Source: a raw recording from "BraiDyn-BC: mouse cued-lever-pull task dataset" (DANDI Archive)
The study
25 water-restricted, head-fixed mice were trained over 15 sessions to pull a lever with the right forelimb within 1 s of a tone and hold it for a water drop, while the dorsal cortex was imaged through the intact skull.

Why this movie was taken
It is one of many recordings collected to relate cortex-wide activity to movement and learning; this excerpt was not chosen for its content. Awake female VG1-GC#119 (VGluT1-Cre::Ai162, 167 days), training day 9. GCaMP6s in excitatory neurons reports population calcium, not single cells. Left panel: blue-excited fluorescence, fixed contrast. Right panel: blue minus violet dF/F against each pixel's 25th percentile in this clip, -5.7% (black) to +24.8% (white); some blood-flow signal may remain on vessels. Olfactory bulbs top, visual cortex bottom, left hemisphere left. 199 frames, 0-59.4 s, about 0.3 s each (9 raw frames averaged), so faster changes are blurred. Motion-corrected by the authors; no bleaching correction stated. Scale not recorded. Tones (0.2 s): 3.8, 37.7 (pull too short, no water), 42.7 s. Water: 4.2, 43.0 s. Lever pulling and licking also occur in bouts between tones.

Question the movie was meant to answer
How does activity across the dorsal cortex vary over time and place, and does it relate to tones, pulls, licks, water or body movement?

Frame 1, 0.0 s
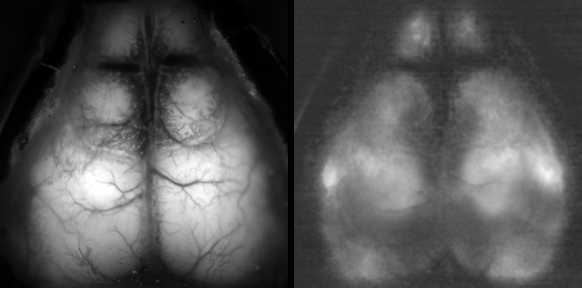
The dorsal cortex of an awake, thirsty mouse is already active here, 3.8 s before the first tone. GCaMP6s brightens when calcium enters spiking excitatory neurons, and each patch sums many cell bodies, dendrites and axons, probably weighted toward the superficial layers. Frontal motor areas plan and drive movement, somatosensory areas behind and lateral to them receive touch and body-position signals through the thalamus, and retrosplenial and visual areas lie further back. Callosal fibres and shared thalamic and arousal inputs link the hemispheres. Since limb pathways largely cross, a right-forelimb pull should engage left sensorimotor cortex most directly, while licking and whole-body movement commonly recruit both sides. The recording asks how tones, pulls, licks and water map onto this network.

At this moment calcium is raised nearly symmetrically in central sensorimotor cortex, probably including limb and trunk territory, with the strongest foci at both lateral margins, perhaps orofacial or secondary somatosensory cortex. Midline and retrosplenial cortex are quieter, posterior visual areas moderately raised, and the olfactory bulbs active, possibly with sniffing. The lever and lick sensors both register an action right now, so this bilateral pattern probably belongs to self-initiated pulling and licking rather than to a cue. A single frame cannot separate the two or tell whether the activity is rising or falling.

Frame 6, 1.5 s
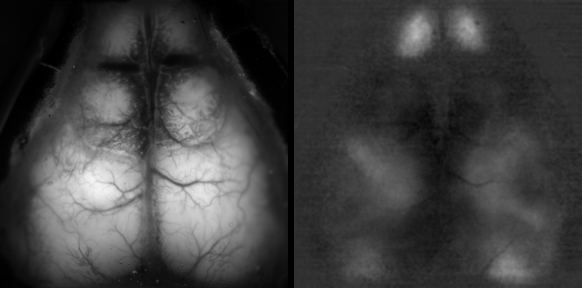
The bout of cortical activity ends before any tone: excitatory populations across both hemispheres probably cut their firing, and calcium is cleared over about a second. Recorded pulling and licking stop by 0.2 s, and the signal holds until about 0.3 s, so the opening frame caught the end of a self-initiated action. Lateral and frontal motor populations decline together from 0.3 s, and frontal cortex reaches baseline first, by 1.2 s. Central somatosensory and posterior visual patches, the right one strongest, outlast them. GCaMP6s decays slowly, so the spiking may have stopped sooner than the signal suggests. Frontal drive switching off before sensory areas fits the end of this action, although different calcium decay or late feedback could give the same order.

Frontal and midline cortex now sits slightly below baseline, through real quieting or a delayed blood-volume change, which vessels darkening against the tissue make plausible. The olfactory bulbs instead peak near 0.9 s, after the movement has ended, and stay high, so this is not a uniform brain-wide drop. Sniffing or odour input could sustain them independently.

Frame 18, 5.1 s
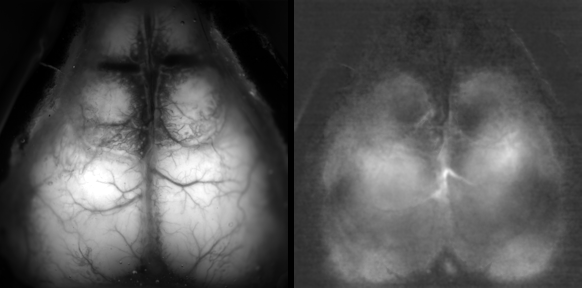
The cortex moves from a quiet state into a rewarded trial, and activity spreads from the midline to both hemispheres. Before the tone, lateral cortex falls well below baseline (2.7-3.6 s) while the load sensor records almost no body movement, so excitatory populations probably fire less while the mouse is still and waiting. The olfactory bulbs fade too, so their earlier activity was a transient.

Around the tone, retrosplenial and adjoining medial cortex rise first, steeply at 3.9 s and to about 12% at 4.2 s, while lateral sensorimotor cortex stays low at 3.9 s. This precedes the recorded pulling and licking, which begin at 4.2-4.3 s. It could be sound-driven, alerting or preparatory input, which the 0.3 s averaging cannot separate. From 4.2 s pulling, licking and water arrive almost together and both hemispheres rise, so water alone cannot be credited. By 5.1 s central sensorimotor cortex is strongest, with the posterior visual patches also raised. A right-forelimb pull alone should favour the left, so this even pattern better fits the added licking, postural movement and arousal. The sharply bright midline vessels warn that blood-flow or brain-motion residue contributes to the broad rise.

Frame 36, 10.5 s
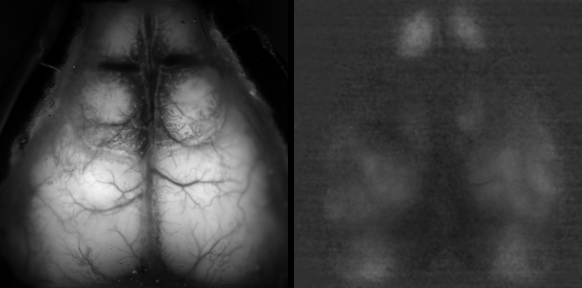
Sensorimotor cortex sustains a bilateral response while the mouse keeps pulling and licking, then shuts down when those actions stop. As the broad rise recedes from retrosplenial cortex, activity concentrates in central sensorimotor territory, probably limb and trunk areas. The right focus reaches its plateau by 6.0 s, and the left catches up by 6.9 s. Lever pulling is recorded throughout, to 9.1 s, and licking in two bouts to 8.9 s, so this early right bias occurs while the right forelimb works the lever. Left-limb bracing, posture and licking could add to the right hemisphere, but uneven optics could too.

Between 8.7 and 10.5 s both foci collapse, within about a second and a half of the last pull, too fast for bleaching and consistent with reduced firing plus GCaMP6s decay. Weak posterior visual patches again outlast frontal cortex, as in the opening bout.

The olfactory bulbs dip at 6.0 s and rise from about 7.2 s, more on the left, before the cortex quiets. This suggests separate drive, perhaps renewed sniffing, rather than release by cortical silence. Midline vessels flare again at 8.7 s and vanish by 9.6 s, so that signal is probably vascular or motion residue.

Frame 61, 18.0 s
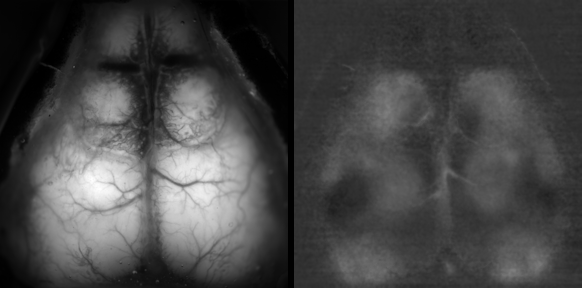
The cortex launches a second bilateral sensorimotor bout with no tone or water, and the mouse is pulling the lever and licking on its own. After a lull at 11.4 s, when visual areas and lateral cortex dip below baseline, activity starts at 11.7 s, just as recorded pulling and licking begin (11.5 s). It is strong by 12.6 s. A second pull at 13.5-14.1 s, with licking to 15.0 s, carries it to 15.6 s. The right focus leads and the left is stronger by the end, repeating the post-water sequence. Self-initiated movement with bodily feedback is therefore enough to recruit this network without a cue or new water.

Activity collapses by 16.8 s, leaving a weak left lateral patch, probably whisker or face cortex. At 17.1-17.4 s medial frontal cortex flares on both sides with that lateral patch, while central foci sit at or below baseline. Pulling and licking resume at 17.3 s. By 18.0 s frontal motor and posterior visual areas are raised, central foci are modest, and both lateral somatosensory territories are low. Medial frontal populations thus lead this movement, and lateral frontal ones join as it starts.

The olfactory bulbs are active during the bout but silent at 18.0 s, supporting separate drive. Midline vessels brighten with each pull, strengthening the vascular or motion reading.

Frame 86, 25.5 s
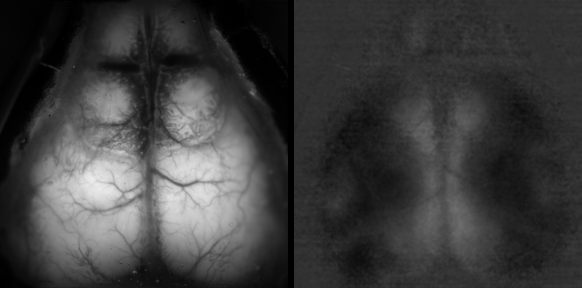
The cortex finishes one self-initiated bout, runs a small second one, and falls into a medial state before and after the second. Pulling has been under way since 17.3 s, so the frontal pattern at 18.0 s was already movement. Central sensorimotor firing builds from 18.6 s, and both hemispheres peak near 20.4 s, the right stronger, as pulling ends (20.3 s). Medial frontal cortex stays low. By 21.6 s the foci have collapsed, with left visual cortex outlasting them.

Retrosplenial cortex, with medial frontal cortex faintly, is then raised at 21.9-22.8 s while lateral cortex sinks. A brief pull with licking (22.9-23.5 s) breaks this state: lateral frontal, central and marginal populations rise on both sides, peak at 23.7 s at about half the previous bout's strength, and fade by 24.6 s.

By 25.5 s medial frontal and retrosplenial cortex are raised together again and lateral sensorimotor cortex falls below baseline. The midline vessels are dark between these bands, so mere vessel flare is unlikely. The load sensor is almost silent at 24-26 s, so the state accompanies stillness. In other mice, areas near the midline share especially strong bilateral fluctuations (PMC6510533). Because retrosplenial cortex rises here without sound, its rise at the first tone, though about twice as large, need not have been purely sound-driven.

The olfactory bulbs outlast the main bout, fall to baseline by 22.8-23.1 s and peak again at 24.3 s, probably with intermittent sniffing.

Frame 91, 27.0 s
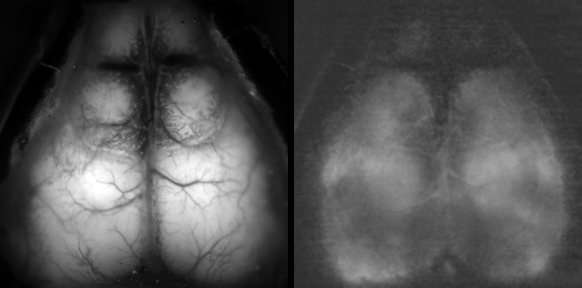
The cortex flips from its medial state into another sensorimotor bout, again without a tone or water, as a self-initiated pull and licking begin together at 26.4 s. The opposition first deepens: through 26.1 s lateral cortex falls further below baseline in both hemispheres while medial frontal and retrosplenial populations stay raised. At 26.4 s the lateral suppression lifts, with left central sensorimotor cortex recovering slightly ahead of the right. By 26.7 s excitatory populations are active in both central foci, the lateral margins, frontal motor cortex and posterior visual areas. The right focus matches the left by 27.0 s, and the midline network no longer stands out.

The medial state therefore ends when movement starts, so it belongs to the pause before action, whether as stillness or as preparation. The small left lead could reflect the crossed right-forelimb command, with licking and posture then engaging both sides, but it lasts only one or two frames. Vessel branches and edges outside the brain brighten too, as expected from motion residue while the mouse moves. The olfactory bulbs dip below baseline at 26.1-26.4 s and recover as the cortex activates, perhaps through a change in breathing.

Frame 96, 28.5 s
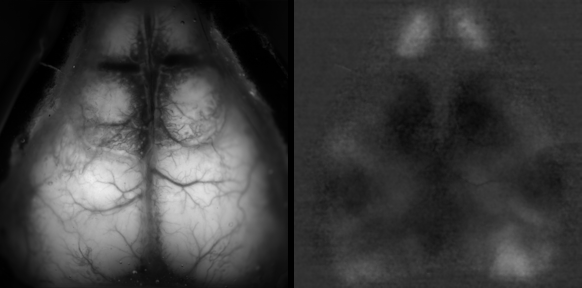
This sensorimotor bout peaks and switches off within about two seconds, tracking a one-second pull and lick that end at 27.4 s, and is much briefer than the post-water response, when pulling lasted five seconds. Excitatory populations in both central foci are strongest at 27.3-27.6 s, with the right now exceeding the left, so the left lead was brief although the right forelimb was pulling. Medial frontal cortex fades first, then lateral frontal and central sensorimotor areas decline through 28.2 s. This front-to-back order again fits motor drive ending before bodily feedback.

By 28.5 s, frontal motor cortex flanking the midline is well below baseline on both sides, and retrosplenial cortex is low too, so the bout does not return at once to the medial state that preceded it. Reduced firing is likely, though delayed blood-volume change could deepen the dip.

Right visual cortex strengthens from 27.6 s while sensorimotor cortex falls, so here it is newly recruited rather than merely slow to decay; visual input or arousal might drive it. The olfactory bulbs rise from 27.3 s and stay active as the cortex quiets, perhaps with renewed sniffing.

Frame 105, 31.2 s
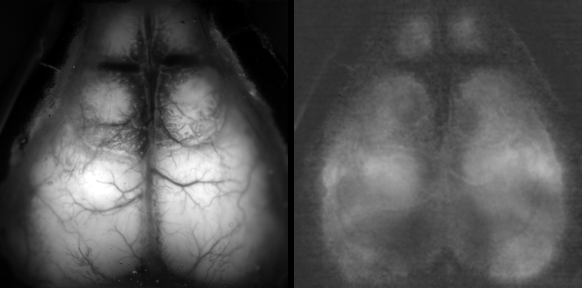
The cortex passes through a deep lull, re-enters its medial state and then launches a sensorimotor bout, again without a tone or water. Through 29.4 s frontal and lateral cortex sinks further below baseline on both sides, probably from reduced firing, with blood volume still adding to the dip. By 30.0 s medial frontal and retrosplenial populations rise together while central sensorimotor and visual areas stay low. The load sensor is almost silent at 28-30 s, so the mouse is still, as in the previous medial state.

That state weakens by 30.3 s, and a self-initiated pull with licking starts at 30.4 s. A broad bilateral rise follows at 30.6 s, though bright midline vessels mix motion or blood-flow residue into it. By 31.2 s activity concentrates in both central foci, the lateral margins, lateral frontal cortex and right visual cortex, while retrosplenial cortex is comparatively low. Neither side clearly leads despite the right-forelimb pull, which fits added licking and posture.

The olfactory bulbs again dip during the medial state and recover with the bout. This repeat suggests a shared shift in arousal or breathing, and makes a purely sound-driven medial rise at the first tone less likely.

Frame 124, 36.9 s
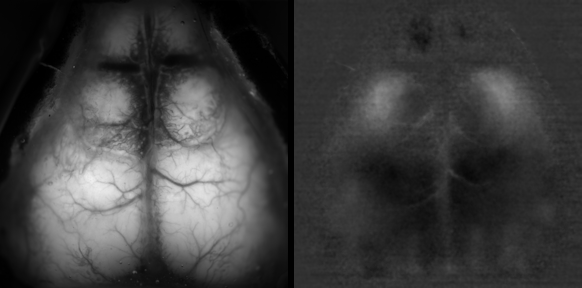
The bout becomes a strong, sustained activation of body and visual cortex, again without a tone or water, then gives way to an almost inverse frontal state. Licking stops at 31.2 s, but lever pulling continues to 34.3 s and the load sensor records its most vigorous body movement of the clip at 32-34 s. By 32.1 s lateral frontal cortex drops to near baseline and stays there, while the central foci, probably limb and trunk areas, rise to over 20% and right visual cortex to about 25%, joined by posterolateral cortex on both sides. Pulling and whole-body movement therefore drive central and posterior cortex without lateral frontal populations, which ties the latter more to licking. Arousal, which raises visual cortex in other mouse recordings, probably contributes. The midline flare at 33.0 s is probably vascular or motion residue.

Central foci fade by 35.1-36.0 s, with visual cortex outlasting them. At 36.6-36.9 s lateral frontal populations fire on both sides while central cortex falls below baseline. No pull, lick contact or notable body movement is recorded, and the 37.7 s tone has not sounded, so this is neither tone-evoked nor overt action. Preparation or anticipation is likely: in other mice anterolateral motor cortex is active while a lick is planned (PMC8285666). Licking that missed the sensor is possible. The olfactory bulbs, active throughout the bout, abruptly drop below baseline, perhaps as sniffing changes.

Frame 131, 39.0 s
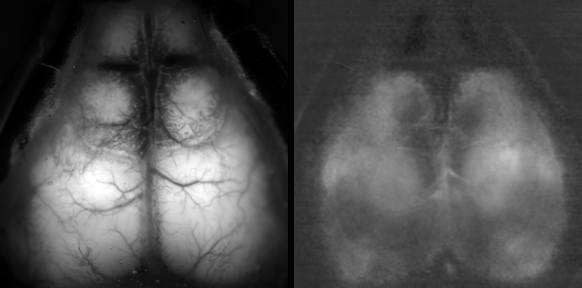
The cortex turns a frontal state into a broad sensorimotor bout, this time after a tone with a failed pull and no water. Before the tone the lateral frontal populations quiet (37.2-37.5 s), while medial frontal cortex stays near baseline and right posterolateral cortex is briefly active. Both lateral frontal foci then surge again from 37.8 s and peak at 38.1 s at about 12-13%, while central and lateral somatosensory areas remain low. The first recorded pull and lick come only at 38.5 s, so this surge precedes the movement by 0.4-0.7 s and fits preparation of a cued lick and pull. The same foci fired at 36.9 s without a cue, so the mouse may have been anticipating the tone, or a self-paced motor plan may have coincided with it. Retrosplenial cortex does not rise here, so its rise at the first tone was not an obligatory response to sound.

Only by 38.7 s, once pulling and licking have begun, do both central foci, the lateral margins and visual areas join, strongest on the right at 39.0 s. Because reward was absent, this delayed rise probably reflects the attempted pull, licking, posture and bodily feedback rather than water. Midline vessels flare just before, adding motion or blood-flow residue. The olfactory bulbs stay below baseline while the bout begins, recovering only partly.

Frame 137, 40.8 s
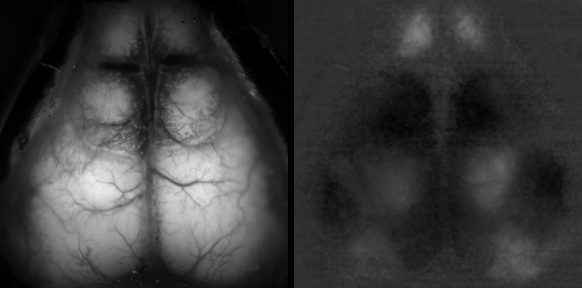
The bout peaks and shuts down within about two seconds, as the failed pull and its licking end at 39.3-39.4 s. Its shortness matches the short action, much briefer than the five seconds of pulling after the first water. Excitatory populations in the central foci and lateral margins are strongest at 39.3-39.6 s, with the right central focus stronger, so the right-forelimb attempt alone is a poor explanation; posture, licking, the other limb and bodily feedback probably contribute.

Frontal motor cortex fades first, from 39.9 s, and falls well below baseline on both sides by 40.8 s, joined by lateral somatosensory cortex, probably whisker territory. Central foci and visual cortex, especially on the right, decay last, repeating the front-to-back shutdown. Reduced firing is likely, with blood volume possibly deepening the dips.

The olfactory bulbs rise from 39.3 s, peak near 40.2 s and remain active as the cortex quiets. They therefore joined this bout late, after the movement ended, perhaps with sniffing resuming after the failed pull.

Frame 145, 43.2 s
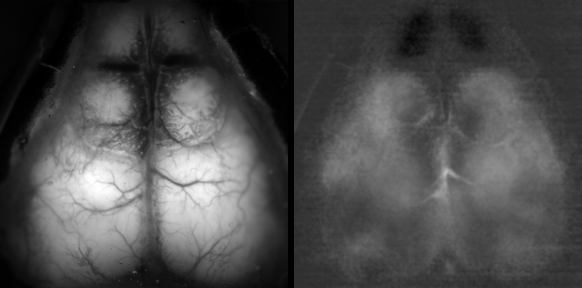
The cortex passes through a medial state into deep lateral quiet, then swings into a second rewarded trial. As the last bout's remnants fade, retrosplenial cortex rises sharply at 41.4 s with a weaker medial frontal rise, and visual cortex dips at 41.7 s. By 42.3 s lateral sensorimotor cortex is far below baseline on both sides, most frontal cortex is low too, and only retrosplenial cortex with a narrow strip near the midline stays slightly raised. This precedes the 42.7 s tone, so the medial state again needs no sound, and little body movement is recorded at 40-42 s, fitting a still, waiting mouse. Both rewarded tones followed such lateral quiet, whereas the failed pull followed a frontal surge, though three trials prove nothing.

At 42.9 s, as pulling and licking begin, lateral frontal foci and retrosplenial cortex are active while lateral somatosensory cortex lags. The frontal start fits cued pulling and licking, and it comes before or with the water at 43.0 s. By 43.2 s activity spreads to both lateral margins and central sensorimotor cortex, probably adding bodily feedback. Sharp midline vessel flares mix blood-flow or motion residue into the medial rise. The olfactory bulbs fall below baseline from 42.0 s and stay there, perhaps with altered breathing.

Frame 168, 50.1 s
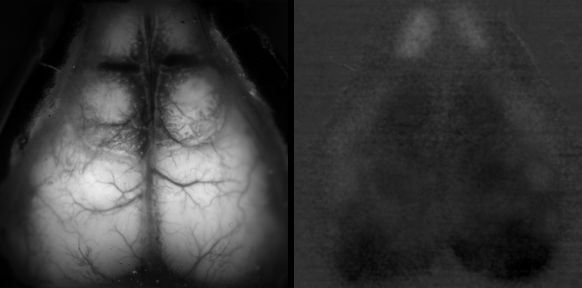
Sensorimotor cortex is active for about six seconds around the second water, but this is two actions rather than one prolonged reward response. Pulling and licking run from 42.9 to about 46.5 s, pause, and return at 48.2-48.7 s. Lateral frontal populations and the lateral margins peak first, at 43.5-43.8 s, then the central foci near 45.9 s. Lateral frontal cortex stays active alongside them, unlike during the pulling without licking at 31.5-34.3 s, which fits the licking. The right anterolateral part of the focus leads at 44.4-45.6 s, and the left is stronger by 46.8 s, repeating the first post-water sequence.

The first wave slumps to a minimum near 47.7 s. Left posterolateral cortex already rises at 48.0 s, and with the new pull both posterolateral areas and the central foci re-engage, peaking at 48.3-48.6 s. They shut down by 49.8 s. Visual cortex is low at 45.6-46.8 s, recovers during the slump and peaks with the second pull, so it does not simply follow sensorimotor drive or arousal. By 50.1 s it is deepest below baseline, breaking its earlier habit of outlasting the other areas.

Midline vessel flares fade by 46.8 s while the foci stay strong, so the tissue response does not depend on that residue. The olfactory bulbs recover by about 45 s and remain active in the final quiet.

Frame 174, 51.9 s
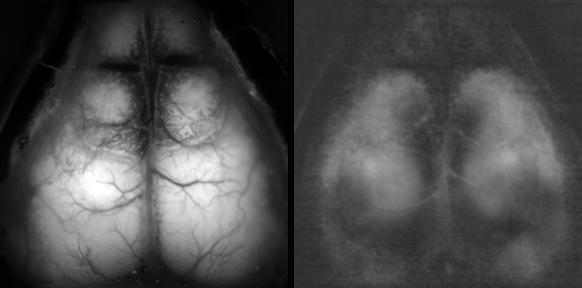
The cortex drops into another deep lull, then launches a bilateral sensorimotor bout within about a second, with no tone or water. At 50.4-50.7 s frontal and lateral sensorimotor cortex sinks far below baseline, more so on the right, probably because excitatory populations fire less between actions. Medial frontal cortex is suppressed as well and retrosplenial cortex is only less affected, so this pause is not the medial state seen before some other bouts. Visual cortex is already recovering.

Suppression lifts at 51.0 s, last in lateral somatosensory cortex, exactly as a self-initiated pull and licking begin (51.0-51.1 s). By 51.3 s lateral frontal, central and posterior visual populations rise together, and the first two, with the lateral margins, strengthen through 51.9 s while the action continues. The right visual patch peaks early and then weakens, so it is not merely a slow remnant here. The lateral frontal involvement again accompanies licking. Midline vessels stay bright, so blood-flow or motion residue contributes.

The olfactory bulbs dip at 51.0-51.6 s and partly recover, again as the cortex activates.

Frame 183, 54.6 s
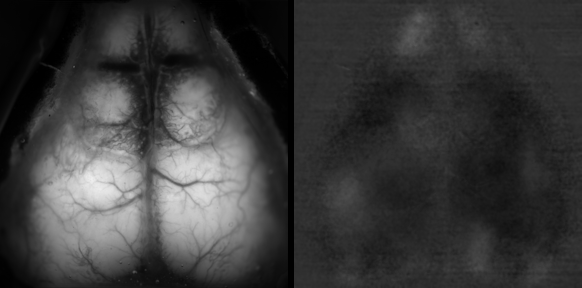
The sensorimotor bout peaks, hands over from frontal to sensory areas and shuts down within about two seconds of the unrewarded pull and licking, which end at 52.2 s. Lateral frontal populations are strongest near 51.9-52.2 s, during licking, and withdraw first, while both central foci peak after the action, near 52.8 s, the right still slightly ahead. This fits bodily feedback outlasting motor drive, although slow GCaMP6s decay also delays the later areas. Midline vessels fade as the foci strengthen, so residue does not explain the peak.

Visual cortex is recruited late on both sides (52.8-54.0 s), together with left posterolateral cortex, which peaks at 52.8-53.1 s, while a compact right medial focus, perhaps hindlimb or trunk cortex, lingers to 53.7 s. By 54.6 s frontal and central populations are below baseline, leaving weak left lateral and right posteromedial patches; medial frontal cortex is only relatively spared.

The olfactory bulbs surge from about 53.1 s, once licking is over, and fade by 54.6 s. Their patchy signal could reflect odour- or sniff-driven mitral and tufted cells, although overlying vessels may also divide it.

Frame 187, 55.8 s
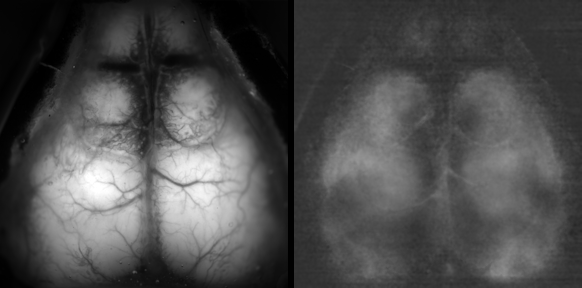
The cortex drops into a short, brain-wide trough and then launches another bilateral sensorimotor bout, with no tone or water, as the mouse pulls and licks on its own (55.2-55.9 s). At 54.9 s frontal, lateral and visual populations are all far below baseline, while the midline is only relatively spared, so this is near-global quiet rather than a clear medial state. The suppression largely lifts by 55.2 s, which is fast for a blood-volume change and favours a real pause and return of excitatory firing.

Left lateral frontal and right visual cortex recover first, while left visual cortex is still low. By 55.5 s lateral frontal, central and lateral-margin populations join on both sides, strengthening through 55.8 s. Medial frontal and retrosplenial cortex stay lower, and lateral somatosensory cortex lags. The early left frontal lead lasts about one frame and could reflect the crossed right-forelimb command, but the rapid bilateral spread fits the licking and posture that go with it. Midline vessels brighten, adding blood-flow or motion residue.

The olfactory bulbs fall to or below baseline by 55.2 s and barely recover, again dipping as a bout begins.

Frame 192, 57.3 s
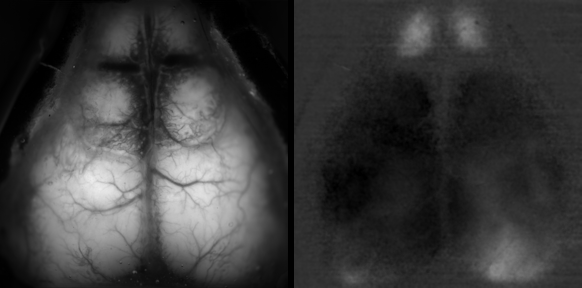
This sensorimotor bout peaks and collapses within about 1.5 s, again without a tone or water, tracking a pull and lick that end at 55.9 s. Lateral frontal and central populations are strongest at about 56.1 s, with the right central focus holding to 56.4 s. The midline vessel flare is already fading by then, so residue does not explain the peak. Frontal cortex then withdraws, and the left hemisphere shuts down ahead of the right: by 57.0 s left medial frontal and lateral somatosensory cortex are below baseline while right central cortex still fades. The early left frontal lead therefore did not become a left-dominated response even though the lever is pulled with the right forelimb, which again points to licking, posture or the other limb, with bodily feedback outlasting motor drive.

Right visual cortex stays strong through 57.3 s in an otherwise suppressed cortex. Its excitatory neurons probably keep firing, perhaps from visual input or lingering arousal.

The olfactory bulbs surge together from 56.1 s, peak at 56.7 s after the action and remain high as the cortex quiets. This dip at bout onset and late rise has now recurred often enough to suggest a delayed coupling, perhaps through resumed sniffing after movement.

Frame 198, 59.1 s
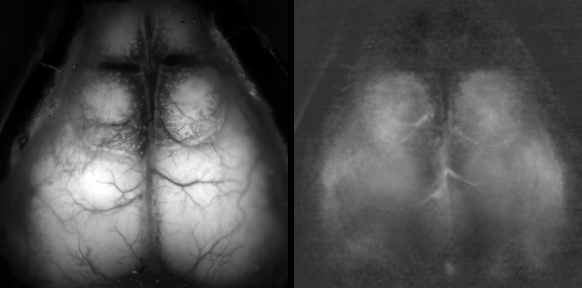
The cortex passes through a brief medial state and a deep lull, then launches another bilateral bout, again without a tone or water. Right visual cortex fades by 57.9 s as retrosplenial cortex becomes modestly raised beside suppressed lateral cortex. At 58.2 s lateral sensorimotor and both visual areas fall far below baseline while the midline is less affected, probably a shared pause in excitatory firing.

Frontal motor populations flanking the midline restart first at 58.5 s, slightly stronger on the right, with weak lateral patches, probably whisker or face cortex, while central and visual areas remain suppressed. Lateral frontal cortex follows at 58.8 s. The recorded licking and pulling begin only at 58.9-59.0 s, so this frontal activity comes about 0.4 s before the detected movement and fits self-initiated motor preparation, although undetected whisker or jaw movement could also start first. Central sensorimotor cortex joins clearly only by 59.1 s, with the movement, as visual cortex recovers, as expected for bodily feedback. The frontal rise precedes the strong midline vessel flare, so blood-flow or motion residue does not explain its start.

The olfactory bulbs fade and drop below baseline by 58.5 s, repeating their dip at bout onset.

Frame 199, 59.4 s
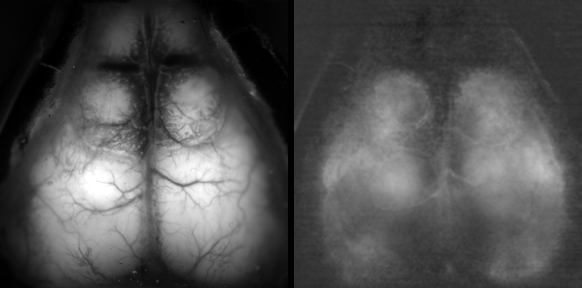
The last bout is still building when the recording ends, as sensory and body areas catch up with the frontal motor drive now that pulling and licking are under way. Within 0.3 s, excitatory populations strengthen in both central sensorimotor foci and at both lateral margins, most strongly on the right margin, and posterior visual cortex rises on both sides. Lateral frontal cortex stays active rather than handing over. Retrosplenial and left lateral somatosensory cortex, the latter probably whisker territory, remain comparatively low. The midline vessel flare weakens as the foci grow, so blood-flow or motion residue does not explain their rise. The olfactory bulbs recover only slightly and still lag the cortex.

Across the minute, every bilateral bout overlaps recorded pulling and licking, with or without a tone or water. Its length follows the length of the pulling: across the ten complete bouts the two are closely related (r about 0.96), which also accounts for the long rewarded responses. Lateral frontal activity goes with licking or precedes movement, while central and visual cortex stay strong during pulling without licking. The olfactory bulbs follow the cortex by roughly 0.9 s. Pulls and licks usually coincide, so their separate contributions remain only partly resolved, and correlation does not show which signals command and which follow.

